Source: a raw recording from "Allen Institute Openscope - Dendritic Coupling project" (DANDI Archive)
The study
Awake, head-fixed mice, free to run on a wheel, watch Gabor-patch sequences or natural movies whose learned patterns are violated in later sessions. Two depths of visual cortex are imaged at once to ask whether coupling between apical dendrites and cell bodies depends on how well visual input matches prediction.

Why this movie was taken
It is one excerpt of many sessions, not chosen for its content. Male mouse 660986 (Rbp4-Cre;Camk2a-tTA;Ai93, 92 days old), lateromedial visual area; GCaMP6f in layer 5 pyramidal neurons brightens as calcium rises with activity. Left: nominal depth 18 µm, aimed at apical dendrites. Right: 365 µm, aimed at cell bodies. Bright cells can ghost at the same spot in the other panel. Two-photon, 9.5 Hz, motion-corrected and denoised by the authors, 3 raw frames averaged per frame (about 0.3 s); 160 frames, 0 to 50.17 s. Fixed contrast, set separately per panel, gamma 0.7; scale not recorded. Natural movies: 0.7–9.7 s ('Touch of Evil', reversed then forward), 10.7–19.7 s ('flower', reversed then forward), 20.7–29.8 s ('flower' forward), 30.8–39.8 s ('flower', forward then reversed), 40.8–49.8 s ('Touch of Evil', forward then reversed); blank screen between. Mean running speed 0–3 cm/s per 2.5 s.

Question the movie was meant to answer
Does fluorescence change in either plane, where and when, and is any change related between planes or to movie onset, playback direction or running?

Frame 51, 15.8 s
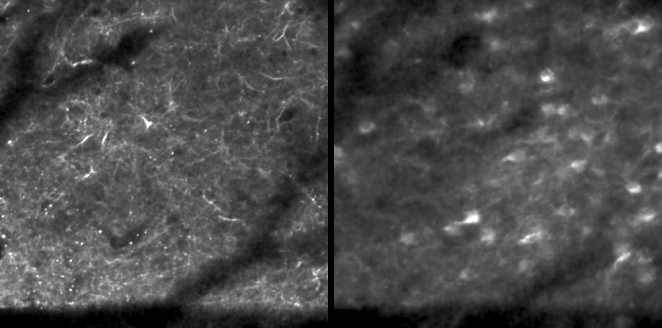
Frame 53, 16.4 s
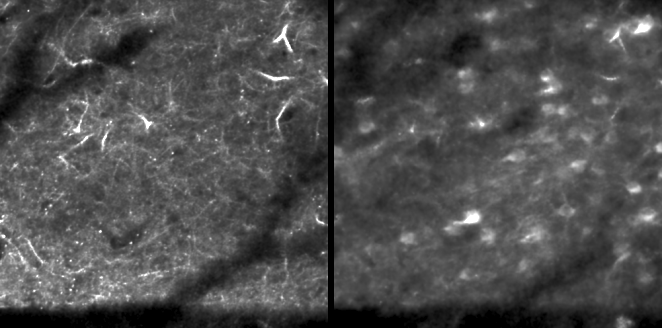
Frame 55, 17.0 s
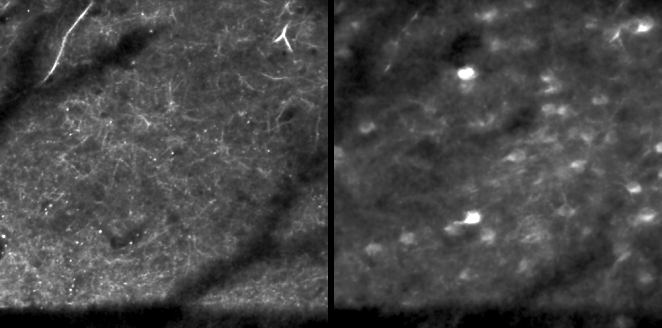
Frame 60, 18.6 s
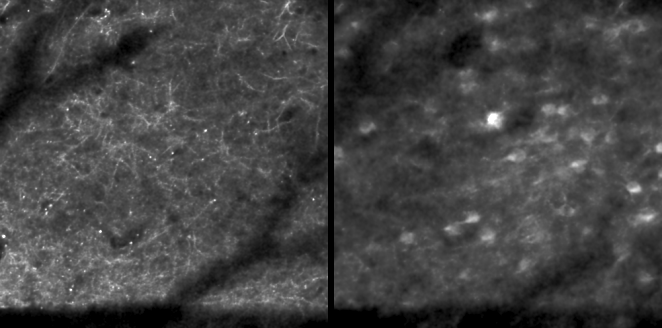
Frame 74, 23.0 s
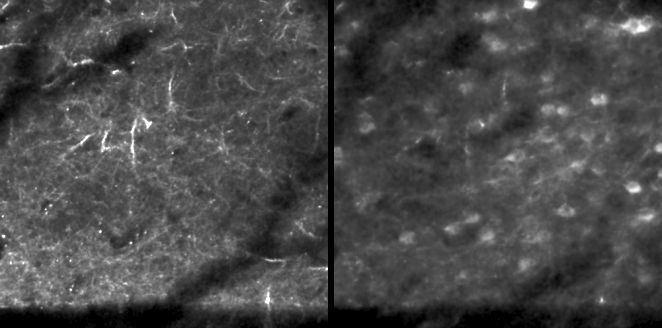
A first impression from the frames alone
A cross-plane group of tuft branches and one distant soma recurs three times, always in presumed forward 'flower'. Seen: the left-of-centre branch point and short segments, the vessel branch and the upper-right-edge soma rise together near 15.8, 23.0 and 32.2 s. The soma is far to the side of the branches and differs in shape, so ghosting cannot explain it. Established: tuft calcium and somatic bursts can be coupled, and co-tuned cells can share input. Inference: this is either one strongly oblique neuron or an ensemble spanning layer 1 and deeper somata. Time from forward start varies (about 0.6, 2.3 and 1.4 s), so strict scene locking looks weak and an internally generated ensemble is a live alternative.

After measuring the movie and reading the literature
Distant cell body and its likely slanted tuft
In one mouse's visual cortex, a group of branches near the brain surface flashed with a deep cell body far to the side in 3 of 3 large events and once the day before, most simply because they belong to one slanted neuron, although the connecting branch was not traced.

First, what could not be shown. No z-stack exists here, so the trunk joining branches to soma was not traced, and the whole session was not available.

Layer 5 pyramidal neurons send one apical dendrite toward the surface, where it splits into a tuft. The first reader saw tuft branches left of centre brighten three times with a cell body at the far upper right. That co-activation is real: 3 of 3 large events, one cell, one clip. The branches move together (r 0.94-0.97), and their mean follows the soma with r 0.85, against at most 0.38 for shifted time. Onsets agree within 0.3 s. Crosstalk is excluded, because ghosts fall at zero offset.

Two details were wrong. The soma is two touching cells: a wedge-shaped one active in 3 of 3 events, and a ring-shaped neighbour strongly active in 1 of 3. And the pairing is not confined to forward 'flower': the day before, the wedge cell and spots on the same branches rose together once, in reversed 'flower'.

I judge one slanted neuron about 85% likely. The ring cell follows a different branch at a similar sideways offset in 4 events over two days. With both cells removed, the rest of the field still prefers that left-down offset in 3 of 3 movies of this mouse, and not the mirror one.

Several measurements go the other way. The wedge cell had a weak fourth event without its branches; the day before, one of its two own events lacked a clear branch response; and the branches rose without it on both other days. Ring-cell pairing held in 4 of 5 testable events on two days but 0 of 4 fifteen days earlier, and 5 of 9 branch events lacked the ring cell. The offset also appears in two other mice, so it is not this animal's signature. It is absent from the single undenoised movie, whose map is dominated by an unexplained corner peak. Passing dendrites, depth changes or fading of weak somatic events could explain the unpaired events, but none was tested. An ensemble of separate cells stays possible at about 10%.

Tuft-wide events shared with the soma, with weaker somatic events fading on the way, are established in V1 (PMC6974354). This is a further case, in LM. What is left as new is the sideways offset, with a practical warning: in this mouse, pairing planes by vertical alignment would probably match wrong cells. Averaging three denoised frames limits timing, but is not expected to create a link between distant sites in two planes.

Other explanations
1. Ensemble of separate neurons sharing input, or internally generated (about 12%). For: co-activation of one soma and one branch group in 4 events cannot exclude it; both partners sometimes rise alone; the common offset is not mouse-specific. Against: branches move together at r 0.94-0.97; touching somata follow different branches; a fixed offset is not expected of shared tuning.

2. Optical crosstalk (under 1%). Ghosts are at zero offset.

3. Movement, arousal or neuropil (about 1%). Traces are locally background-subtracted; speed bins for the events are 3, 0 and 0 cm/s. Motion was not measured.

4. Chance (about 1%): shift tests in checks. The pair was chosen because it coincided, so these tests are partly circular; the day-before event is independent of that choice, but its frame was noticed before testing.

5. Separate claim, forward-'flower' selectivity: not supported. Forward flower fills about 18 of 50 s, so 3 of 3 has post hoc probability about 0.05, and 1 of 1 day-before event falls in reversed 'flower'. The exact reversal times inside clips are presumed. Two clips that begin forward give onsets 0.9 s apart (2.3 and 1.4 s), against strict scene locking.

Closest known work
PMC6974354 (Francioni et al. 2019), passages opened, is nearest. Same: layer 5 tuft events are global across branches (sibling r 0.92), almost all tuft events appear in the soma, and about 40% of somatic events attenuate toward the tuft. Differs: V1 neurons imaged semi-simultaneously, not a dense Rbp4 field in LM. Left as new: only this LM instance and the sideways soma-tuft offset, which I did not see in the passages read.

PMC10860604 (2024), passages opened: somata and distal dendrites not from the same neurons.

PMC10192216 (2023), passages opened: dendrite regions include segments of the same neuron; no soma pairing seen.

Beaulieu-Laroche et al. 2019: not found; known only as cited in PMC6974354.

PMC13537764 (frontal cortex tuft and soma): search result only, not opened.

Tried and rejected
Single-ROI centroid vectors: mean shift only (-11,+4) px in the main clip, with no clear direction; this went against the offset reading, and the method was dropped because averages over the dense shallow plane are noisy.

Event counts by quadrant: main left-down 104 against shift maximum 89, but left-up is equally raised in rec_15985156 (118, maximum 98).

A z>5 threshold on registered movies found no W event on either other day. A high-pass trace found W at frame 138 the day before. In rec_15985060 W peaks at 54 and 125, but the ring cell is stronger at both, so bleed is likely.

The small hub bump at 38.5 s comes with a rise at the same place in the deep plane and is not counted. W in the day-before movie has no shallow partner above r 0.5 over the whole clip, nor do W or the ring cell 15 days before.

Other mice: rec_15983930 peaks differ between versions of the test.

PROCESSING. All three movies of this mouse are author-denoised, with 3 raw frames averaged. Averaging limits timing to about 0.3 s and could hide lags. Denoising is not expected to link sites 190 px apart in two planes (inference), but the pair was not tested in undenoised data. The 50 s excerpt allows only a few events; registration between days and depths (18, 25, 20 µm) is approximate.

